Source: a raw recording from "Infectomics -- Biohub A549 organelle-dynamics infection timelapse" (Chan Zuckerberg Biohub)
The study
Live A549 human lung adenocarcinoma cells were imaged in 3D over time on Mantis, a combined label-free and light-sheet microscope. With this marker, the archive holds 45 fields with dengue virus (MOI 5, five wells) and 9 uninfected control fields (one well). Fields of one well can overlap, so they are not independent replicates.

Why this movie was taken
It is one dengue field from this routine collection, not chosen for what it shows, and may be uneventful. Left: fluorescence, green = SEC61B (endoplasmic reticulum), magenta = pAL40 (viral infection reporter). The record does not explain how pAL40 works; from general knowledge, flavivirus sensors of this kind are anchored in the ER and move into the nucleus once the viral protease cuts them. Right: label-free phase of the same field, one plane. There are 67 frames, 30 min apart, from 3 to 36 h after infection (taking the archive's 'hours post perturbation' as the first frame); 0.227 µm per pixel. Fluorescence is a projection that may not span the whole cell depth, shown at gamma 0.7 with fixed contrast; the brightest parts can saturate. Bleaching, drift and focus are uncorrected. Machine-predicted channels are not shown.

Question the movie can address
Do the reporter's location, the ER signal and cell shape or number change over time after dengue virus is added, and if so when and in which cells?

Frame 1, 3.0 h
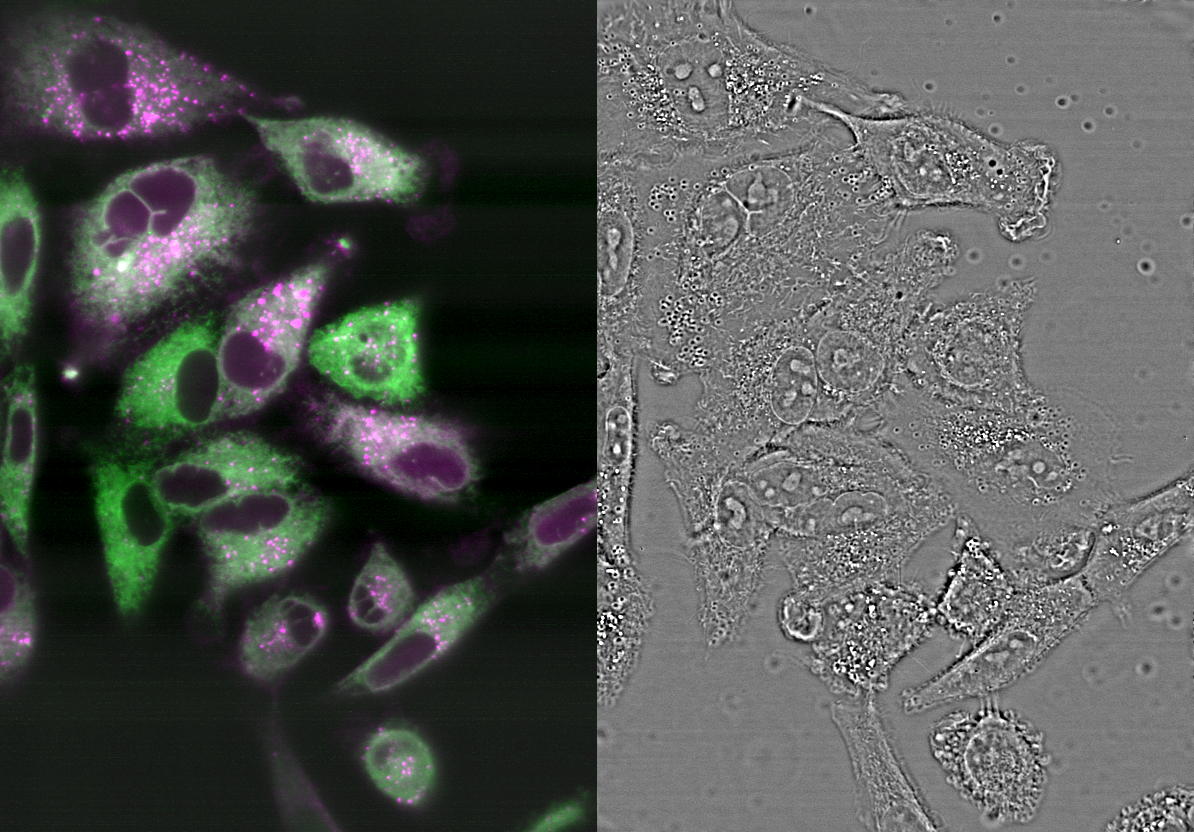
These A549 lung epithelial cells are in the earliest part of a possible dengue infection, and nothing yet separates infected from uninfected cells. SEC61B belongs to the translocon, the ER channel that threads new proteins into or across the membrane. It outlines a reticular ER that is dense around each nucleus and thins toward the cell edge, and it traces the nuclear envelope, including folds that cross or indent some nuclei. Dengue is known to depend on this organelle: its RNA is translated there as one polyprotein, cut partly by the viral NS2B-NS3 protease, and replicated in remodelled ER membranes. If pAL40 works like similar sensors, protease activity should release it into the nucleus.

At 3 h, pAL40 lies mostly in the cytoplasm, as a diffuse ER-like signal plus bright puncta, which may be lysosomes or reporter aggregates. Several nuclei already hold a dim pAL40 haze, strongest in cells that express more reporter, so it is probably baseline leak or out-of-focus light; a later rise must be judged cell by cell. SEC61B level also varies widely between cells. Phase contrast shows mostly spread, attached cells with clear nucleoli, many granules and some ruffled edges, alongside a few compact, granular ones, so there is room to spread, divide or detach.

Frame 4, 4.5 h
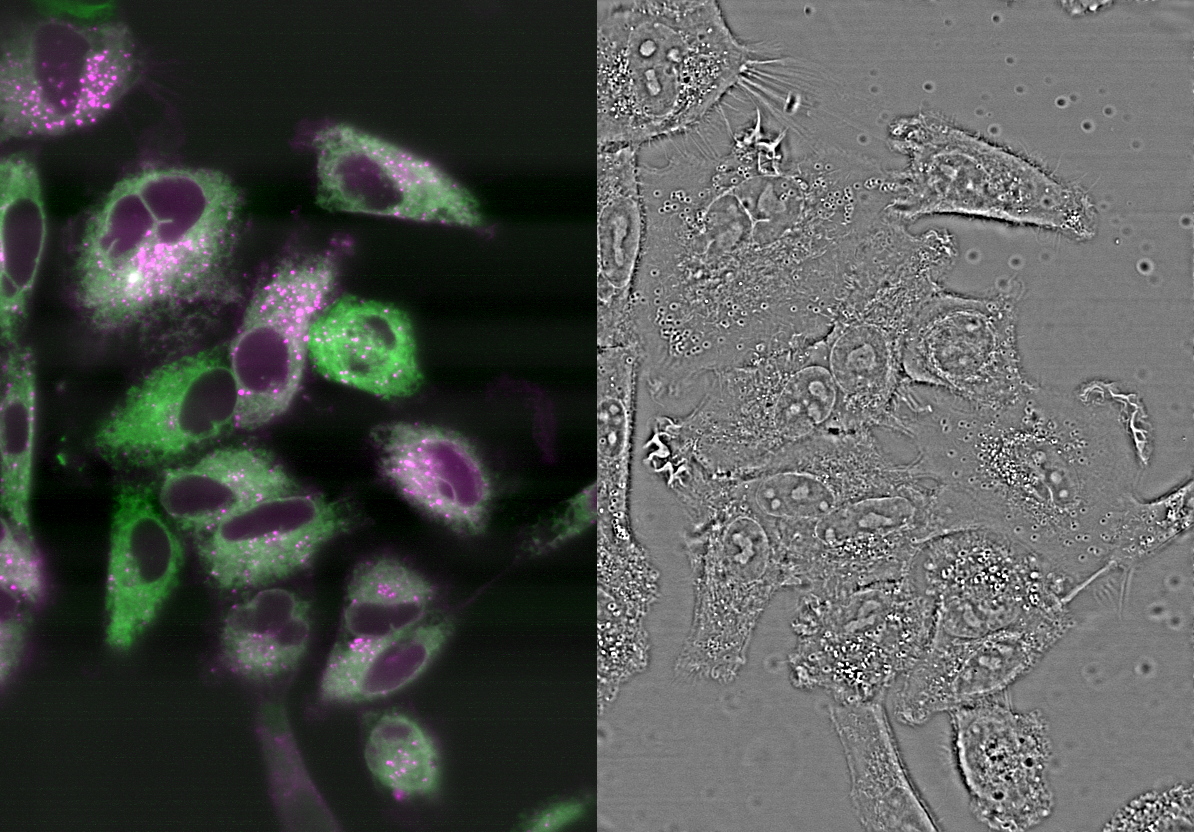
The cells are mainly crawling and respreading, and no cell yet shows a convincing sign of viral protease activity. pAL40 stays in puncta and the ER-like cytoplasmic pool, and the nuclear haze does not rise steadily in any cell I can follow. At this stage that fits infection still at entry or early translation, but equally no infection.

The large cell at the upper edge loses contact with its neighbour and pulls in its long tail between 4.0 and 4.5 h, leaving thin retraction fibres still attached to the substrate. A compact, granular cell low in the cluster spreads against its neighbour by 3.5 h, so its earlier shape was not a sign of dying. The cell at the cluster's free side gathers its ER and puncta around the nucleus, while a ruffle forms at the outer margin beyond it.

Ruffles carry faint pAL40 with little SEC61B, so some reporter probably lies outside the ER; a soluble fraction could also explain the baseline nuclear haze.

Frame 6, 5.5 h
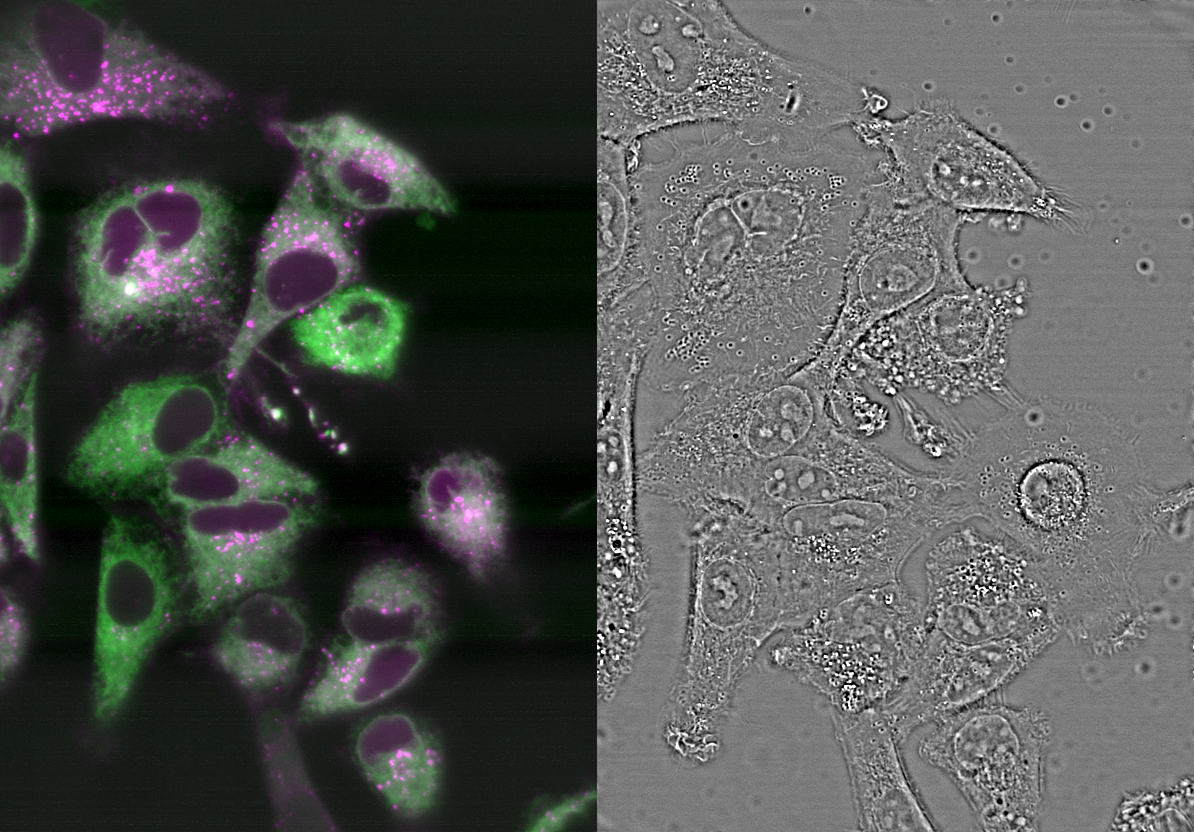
The cells are still remodelling their shapes and contacts, with no sustained nuclear rise of pAL40 that would point to viral protease activity. The large upper cell, which had retracted its tail, sends a broad protrusion back out, carrying puncta and thin ER forward, and by 5.5 h it meets the motile cell beyond it. The central puncta-rich cell stretches toward that same neighbour.

Beside this cell's narrowed rear, beaded strands holding both SEC61B and pAL40 appear faintly at 5.0 h and are clear by 5.5 h. They are probably ER-containing membrane drawn into retraction tethers, though debris from a neighbour is possible.

The flat cell on the free side seems to repolarise: its ruffle disappears, its puncta shift to the other side of the nucleus, and a lamella spreads that way. Its centre turns sharply round in phase by 5.5 h, but the nuclear outline persists, so I would not call this mitosis or death. The compact bottom cell flattens, again arguing against early cell death.

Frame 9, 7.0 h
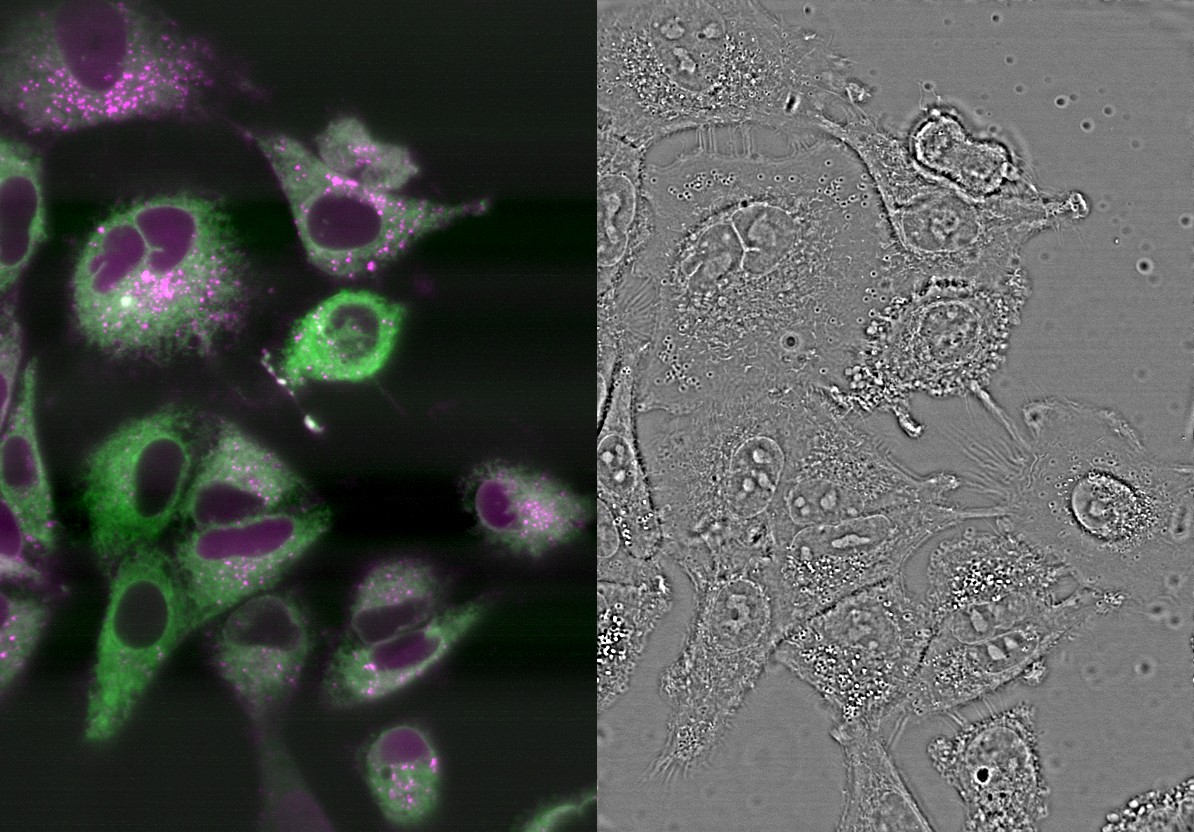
Contact and adhesion remodelling still dominate, but one motile cell at the cluster's upper free edge now rounds abruptly. It keeps a clear nucleus and a stretched, taut body at 6.5 h. By 7.0 h it is a thick-edged, two-lobed body whose ER and pAL40 fill the middle, with no clear nuclear outline. Mitotic entry with envelope breakdown could do this, but so could detachment or being out of focus; I see no chromosomes to settle it.

The puncta-rich neighbour releases its rear by 6.0 h and then extends a process outward. The beaded strands remain after that rear is gone, supporting shed tether membrane, though they now abut the SEC61B-rich cell. The flat free-side cell crawls outward over trailing retraction fibres, its nucleus intact, so its earlier rounding was not mitosis.

The bottom cell's nuclear pAL40 looks somewhat stronger as it compacts, so I would not yet read this as protease activity.

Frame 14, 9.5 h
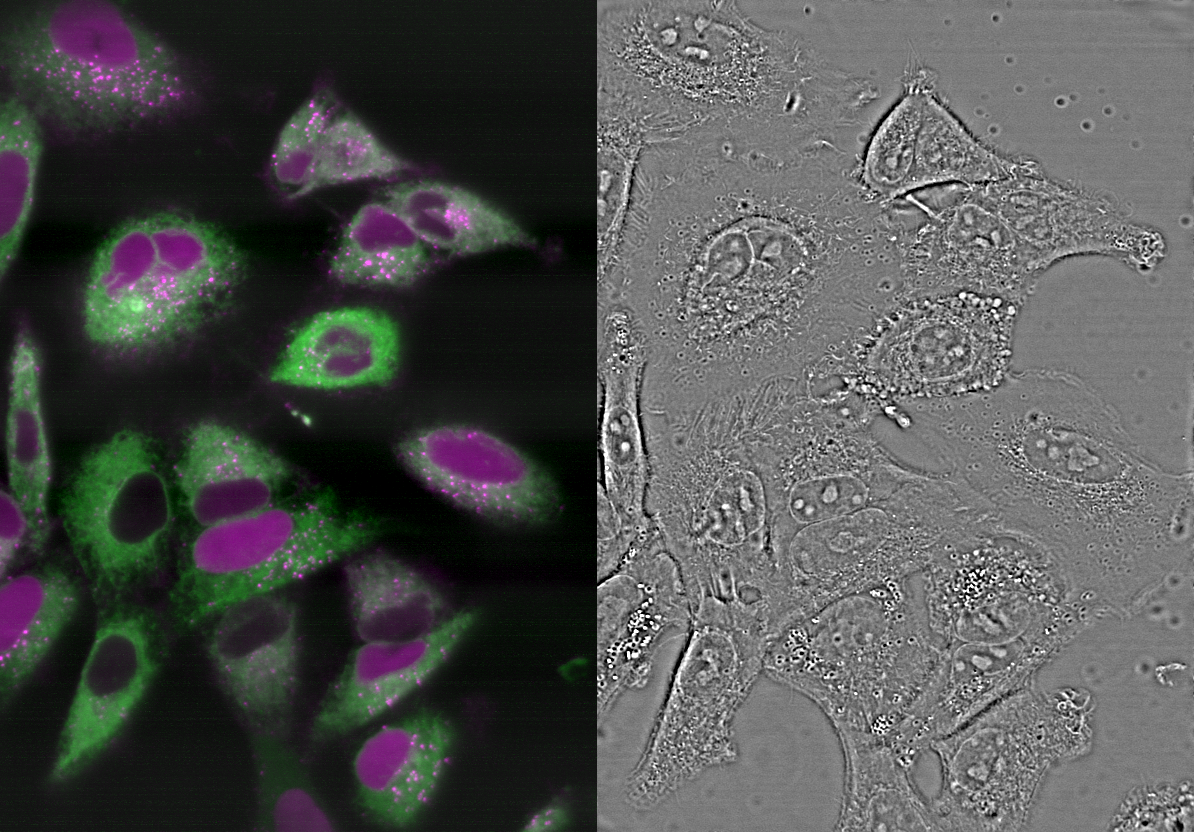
Several cells now show the first sustained rise in nuclear pAL40, the pattern expected if viral protease is freeing the reporter. The lower triangular cell of the central cluster leads from about 7.5 h, its nuclear signal roughly doubling by 9.5 h. The bottom cell and the flat free-side cell follow from 8 to 9 h, while the triangular cell's upper partner and the SEC61B-rich cells beside it stay dim. Such contrast between neighbours argues against a field-wide imaging change. In uninfected fields nuclei stay dimmer than their cytoplasm at this age, so leak or rising expression alone is unlikely. A similar ER-anchored dengue sensor also starts entering nuclei about 8 h after infection (PMC9640912). SEC61B shows no matching ER collapse.

The two-lobed cell was dividing: by 7.5 h it is two cells with re-formed nuclei, so detachment was the wrong alternative. Its puncta-rich neighbour rounds by 8.0 h and becomes two cells by 8.5 h. By 9.5 h the daughters are respreading in mixed pairs, so these cells still complete division and re-adhere. Their nuclear pAL40 is harder to interpret, because envelope breakdown at mitosis could mix soluble reporter into new nuclei without protease.

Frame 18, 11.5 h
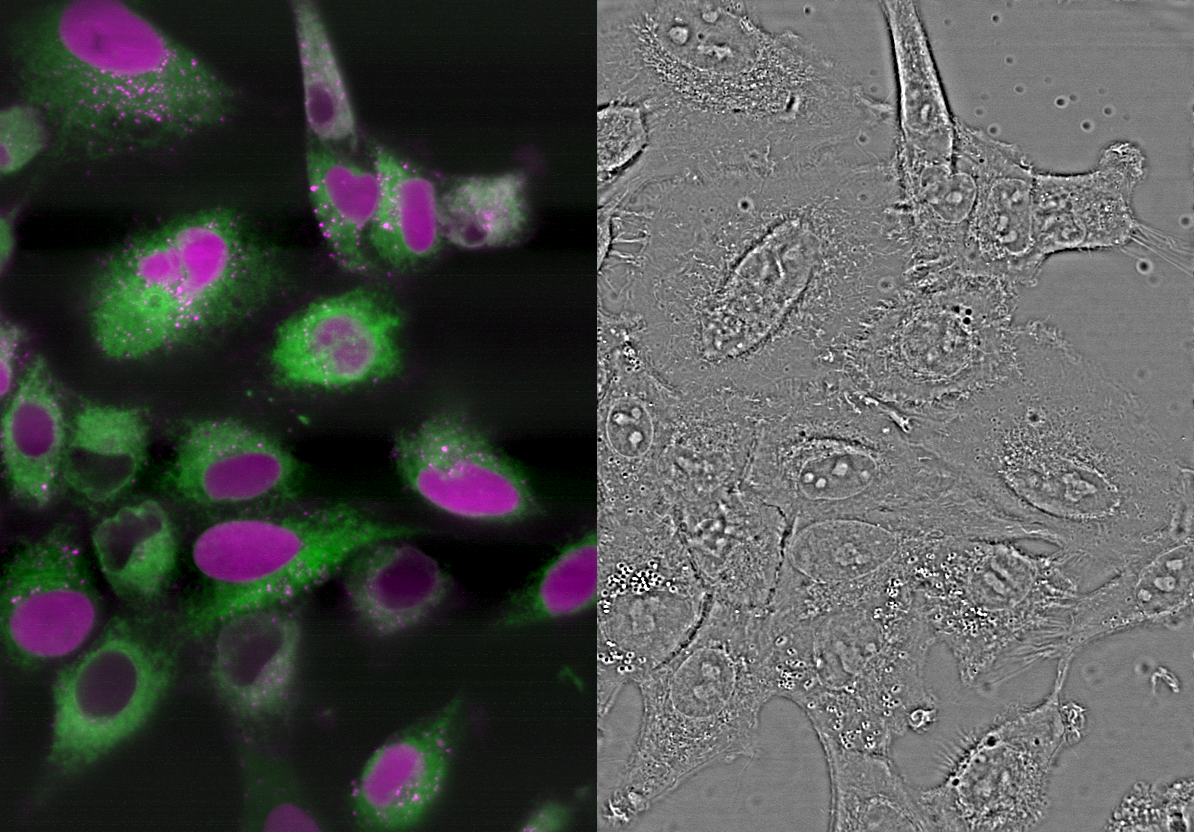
The nuclear rise of pAL40 continues and spreads to more cells, consistent with growing viral protease activity. By 10.5 h about half the nuclei I can measure are at least 1.5 times as bright as their cytoplasm; in uninfected fields of the same age none outshines its cytoplasm. The triangular cell's upper partner, dim at 9.5 h, brightens steadily to 11.5 h, and the large upper cell and flat free-side cell also rise. The large cell with the folded nucleus brightens too, but unevenly: one lobe dims at 10.0 h and then becomes the brightest, so refolding or changing thickness probably contributes.

The puncta-rich daughters, apparently sisters in different pairs, brighten together well after their nuclei re-formed, while their paler partners stay dim. This gradual rise weakens simple mixing at mitosis as the explanation, although slow import of soluble reporter remains possible.

The SEC61B-rich cell beside the triangular pair divides: its ER surrounds a dark chromosome-like band at 10.0 h, and two daughters are present by 10.5 h. Their nuclei stay dark at 11.5 h, showing that mitosis alone need not load the nucleus, though this cell carries little reporter. I see no cell death or general ER collapse.

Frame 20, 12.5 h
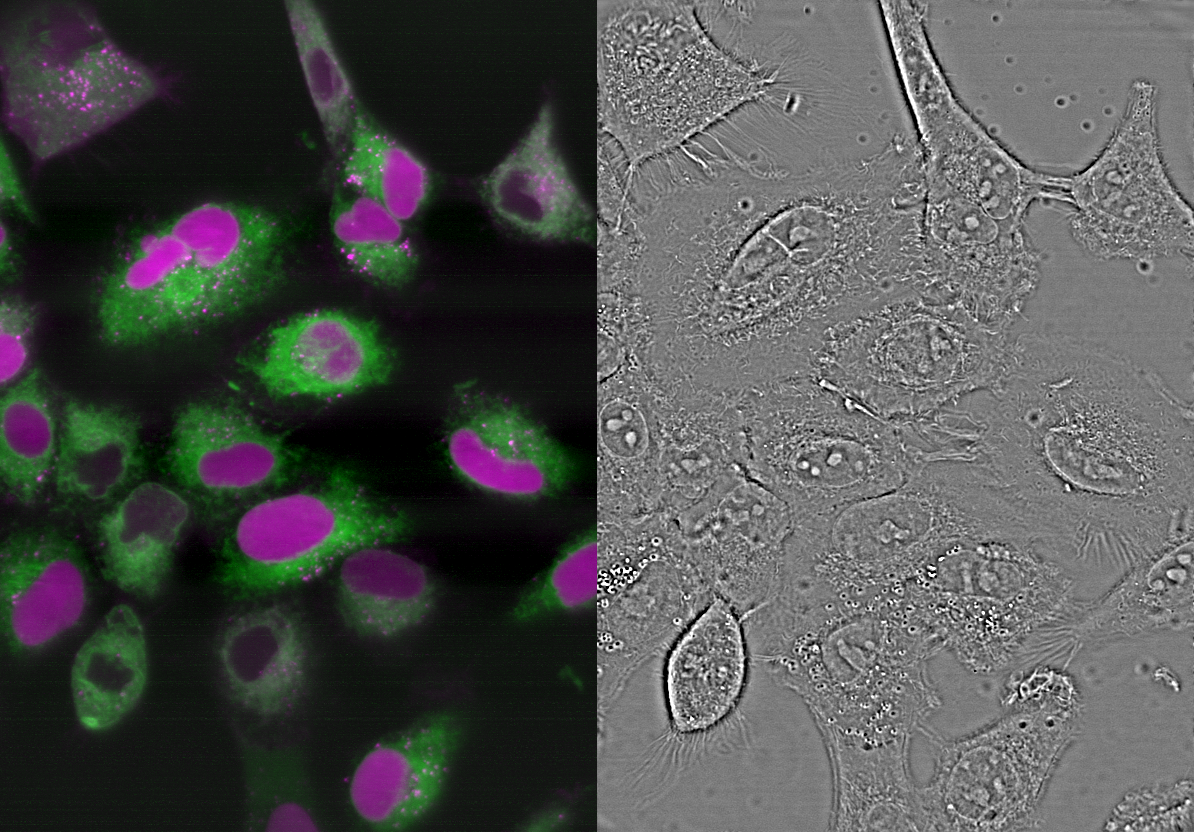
Two more cells appear to enter mitosis, and one shows that the nuclear pAL40 is mobile. The large upper cell keeps a bright nucleus through 12.0 h, then by 12.5 h draws in its edges over retraction fibres. Its pAL40 now fills the cell diffusely, with puncta remaining and no clear nuclear outline. Nuclear envelope breakdown is the likeliest cause, freeing soluble reporter into the cytoplasm; rupture, or the nucleus shifting partly out of view, is possible. This would not mean that protease activity has fallen. The SEC61B-rich cell at the lower edge of the cluster also contracts over retraction fibres, its ER around an irregular dark centre that probably contains condensing chromosomes.

The pale cell beside the triangular pair gains nuclear pAL40 by 12.0 h and holds it, so the rise still reaches new cells. The lower SEC61B-rich daughter now shows a faint nuclear haze, the upper stays dark. The puncta-rich sisters draw together while one pale partner crawls away, leaving thin tethers.

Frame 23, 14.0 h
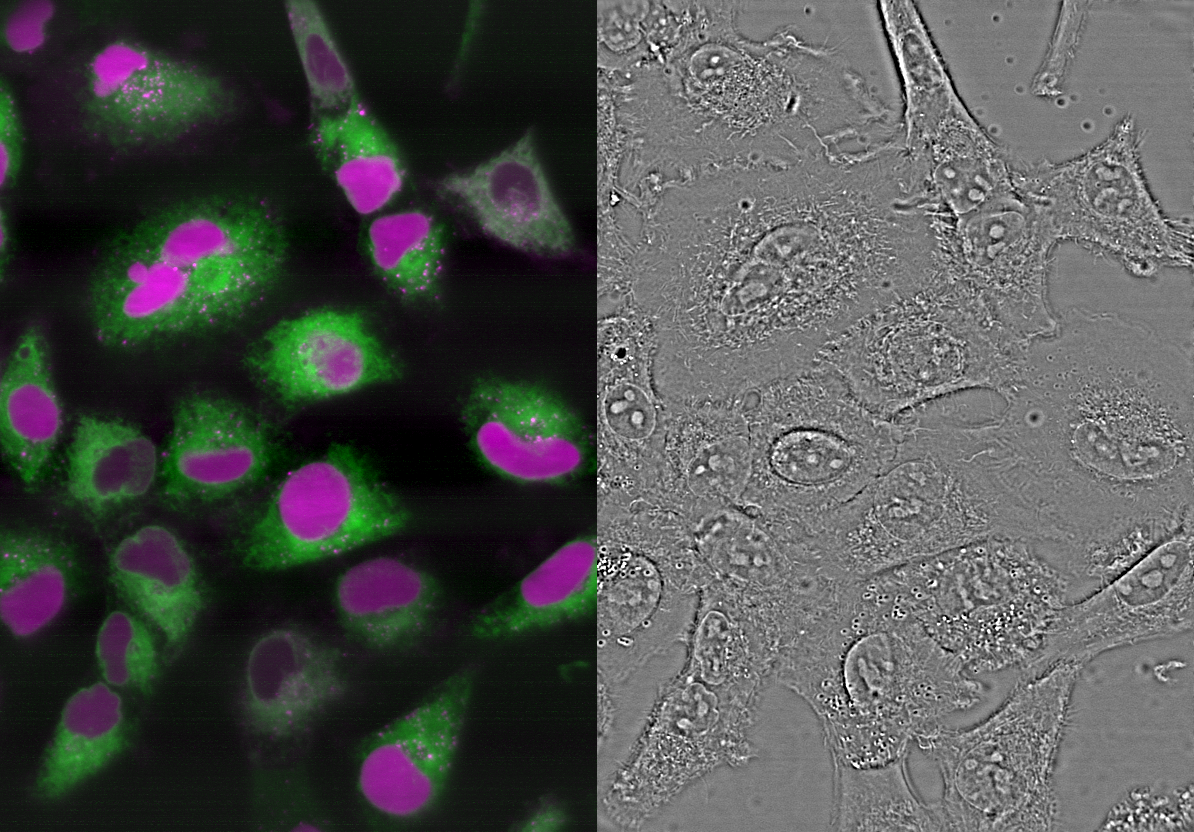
The large upper cell's loss of its nuclear outline was mitosis. At 13.0 h its contracted body still holds diffuse pAL40, and by 13.5 h this cell is respreading with a brightly loaded nucleus, while a second bright nucleus, probably its sister's, appears at the field edge. The soluble pAL40 pool therefore returns to re-formed nuclei within about 30 to 60 min. This makes slow import a weaker explanation for the puncta-rich sisters' gradual rise, and continuing cleavage likelier, since nuclei in uninfected fields do not fill. It also means daughters can inherit a nuclear signal without new protease activity.

The SEC61B-rich cell at the lower edge also divides: two daughters are present at 13.0 h. By 14.0 h, as they spread, the nucleus of the daughter I can follow is about twice as bright as its mother's was. That is more than inheritance readily explains, although a smaller, thicker nucleus may add. The central SEC61B-rich cell retracts with a ragged, beaded edge, then respreads by 14.0 h, its indented nucleus still paler than the fully loaded ones. Its ER shows small dark gaps, possibly vacuoles, but I see no general ER collapse and no death.

